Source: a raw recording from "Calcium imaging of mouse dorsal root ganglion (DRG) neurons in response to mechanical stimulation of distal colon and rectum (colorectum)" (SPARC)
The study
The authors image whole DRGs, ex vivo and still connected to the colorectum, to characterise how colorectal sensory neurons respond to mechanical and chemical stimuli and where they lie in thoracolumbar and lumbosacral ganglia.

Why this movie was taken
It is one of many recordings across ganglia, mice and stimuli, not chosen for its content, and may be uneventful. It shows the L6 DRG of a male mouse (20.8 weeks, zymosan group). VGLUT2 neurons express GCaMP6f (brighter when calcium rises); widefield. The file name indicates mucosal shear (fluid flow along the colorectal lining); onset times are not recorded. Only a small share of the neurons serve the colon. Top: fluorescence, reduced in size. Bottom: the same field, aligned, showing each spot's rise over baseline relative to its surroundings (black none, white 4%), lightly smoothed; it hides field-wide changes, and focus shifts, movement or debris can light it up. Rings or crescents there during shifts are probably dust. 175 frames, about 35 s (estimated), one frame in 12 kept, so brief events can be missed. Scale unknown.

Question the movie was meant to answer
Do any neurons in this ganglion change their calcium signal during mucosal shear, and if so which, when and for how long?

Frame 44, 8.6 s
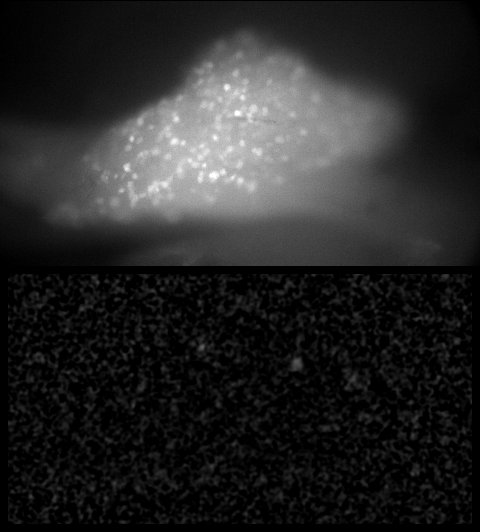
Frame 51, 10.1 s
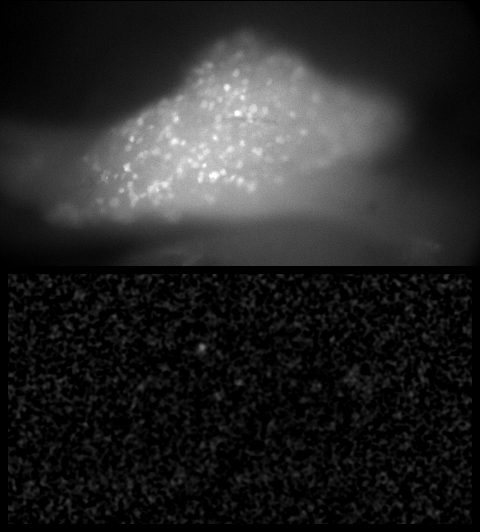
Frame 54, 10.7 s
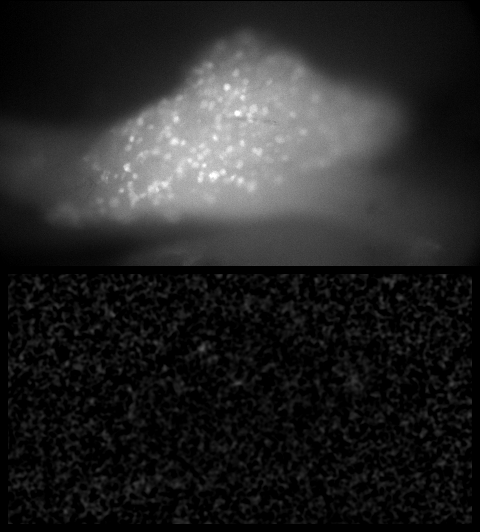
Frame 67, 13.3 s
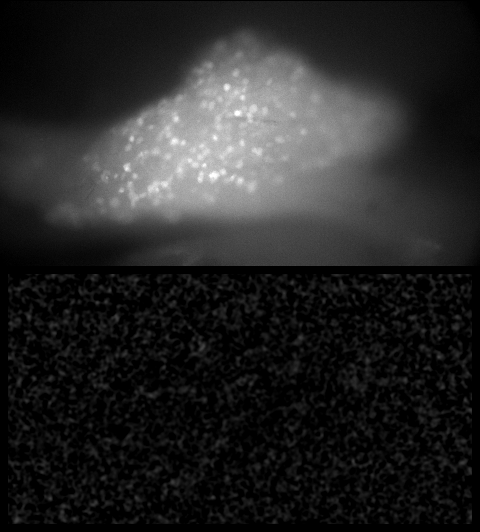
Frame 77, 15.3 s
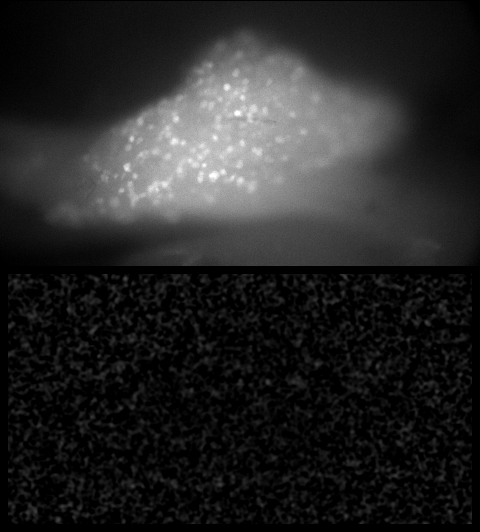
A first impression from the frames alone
The strongest signal is confined to about half a soma width. Seen: it brightens without widening; the notes record 6-8% in the fluorescence while the other side of the soma and the fibre stay constant. Other candidates are soma-sized or blurred. Established: spikes invading a soma usually raise calcium through the whole soma. Inference: this could be a small neuron, the stem axon or its coiled initial part, or a local compartment holding calcium without whole-soma invasion. A bright particle remains possible. A local signal would mean soma-sized regions of interest miss some activity.

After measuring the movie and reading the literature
Tiny calcium signal beside a nerve cell body
A pinpoint flickering calcium signal at the edge of one bright nerve cell body is real and leaves that cell body unchanged, but it is more likely a separate small, dim neuron than part of the larger cell, and this recording cannot settle which.

The tests that would decide what this is, a z-stack, an axon label and full-resolution images, cannot be run on this file. One shape test came out partly against my reading. The claim concerns one spot in one movie.

Colon sensory neurons are few in this ganglion, and each is normally read as a cell-body-sized patch of GCaMP6f fluorescence. The first reader noticed that the strongest signal is only about half a cell body wide.

That is seen in the pixels. The spot is 3.5 pixels across and keeps its width and place while brightening. It follows the tissue's 0.3-pixel drift. The adjoining cell body does not take part: its top changes by 0.16+-0.12%, while the spot rises by about 58% of that cell's net brightness. Two details needed correcting: the rise reaches about 11%, and it consists of separate events near frames 11, 34, 74 and 95, then a climb to a plateau.

The cause is inferred. The spot sits on the cell body's edge, 4.4 pixels from its centre, in the small tail of in-focus bright cells. Another active source is 8.4 x 6.4 pixels in this plane but 4.2 x 3.8 in the other, so focus alone may explain why other candidates look larger. Five of 11 clear sources that I picked in the other three shear movies are as narrow; 3 of those 5 are more than 6 pixels from a bright peak. Adjacency is unremarkable: 42% of the local area is as close to one. The decay of about 1.4 s and the plateau match what the laboratory reports for spiking cell bodies. A small, dim neuron is the best reading, about 65%.

Against it: no second cell is visible at rest, and the narrow look-alikes also lack one, so they cannot tell a dim cell from a process. A faint tail leaves the spot downwards, away from the cell body (0.095+-0.010 against 0.010 above). Its timing does not decide between a process and blur. I therefore give an axonal source about 22%, and 15% to the novel form, activity that never reaches its own cell body.

The display did not create the spot, since it is in the fluorescence panel. Reduced size, one frame in 12 and widefield projection could hide a connecting process or overlay two cells.

The spot was silent in the same-plane distension recording. Whether shear drove it is untested: onset times are missing and it was active in the first seconds. The nearest paper opened, PMC6513768, reads cell bodies only; what remains new is one unexplained narrow source.

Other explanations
(a) Stem axon, hillock or coiled initial segment of this soma or another neuron, without detectable rise in this soma: about 22%. FOR: position at the soma edge, no resting contrast, the one-sided tail (0.095+-0.010 below against 0.010 above). AGAINST: core nearly round; no slope on the soma beyond its near edge; spikes in a stem axon normally invade the soma (established), yet its rise is bounded at a few percent. Not excluded.
(b) Local domain inside this soma: about 4%. AGAINST: half of it lies outside the soma's half-height contour; tail points away; no spread over about 20 s.
(c) Debris or mobile particle: about 4%. AGAINST: centroid fixed within about 0.15 px, constant width, repeated return to baseline, same place and size early and late.
(d) Dust, hot pixel, focus or registration error: about 2%. AGAINST: follows the 0.3-px tissue drift in y; neighbours flat. Noted against: correlation with the shift trace is -0.46 and -0.30 (frame differences -0.28, -0.05), which is too weak, with drift too small, to make an 11% change at one point only.
(e) Satellite glia or other cell: about 3%. The reporter is VGLUT2-Cre driven.
Being next to a cell body is not informative: 42% of the local area, 31% of the ganglion, lies 3-6 px from a blob centre.

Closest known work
Nearest: PMC6513768 (opened in part), same group, 791 colorectal neurons. Same: transients returning in 1-2 s, summating above 0.5 Hz, checked against intracellular spikes. Differs: soma regions only, no spot size against soma. Left as new: one narrow source beside an unresponsive soma, with no mechanism shown.
PMC7991386 (opened in part): 1.3-s transients, raised baseline above 0.5 Hz. Differs: no subcellular claim.
PMC9166549 (opened): commentary on a DRG axon initial segment driving spontaneous activity after nerve injury. Differs: activity read from neurons, segment stained afterwards, present in medium and large cells; no segment-only calcium described.
PMC11017743 (opened in part): spontaneous DRG calcium activity in inflammation. Differs: in vivo, neuron regions.
PMC6625980 (opened in part): spontaneous transients of 5.8 s; nothing on axon-only calcium in passages read.
PMC9847955, PMC4686302 (abstracts only): T-junction filtering, not calcium confined beside a soma.

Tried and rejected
Whole-soma rise: rejected by regression map and injection test. Moving particle: rejected. Camera-fixed defect: rejected. Motion artefact: rejected. Resting outline of a second cell, by subtracting the same-plane distension movie: not found. Shape test: core nearly round but with a one-sided tail, which came out partly against my reading. Timing of the tail: lag curve flat (0.59-0.65 over +-3 frames) and short-term correlation only 0.19, similar to a control side (0.15), so timing does not decide. Side controls: late change 1.03% left, 0.57% above, 0.31% right, against 1.59% below. Some automatic static-blob fits failed, including at the spot; the soma offset rests on a check. An early flat-background soma fit was too wide and was replaced. Stimulus timing: onset not recorded, not attempted. My earlier wording that look-alikes lie "mostly away from bright cell bodies" had no count; it is 3 of 5.

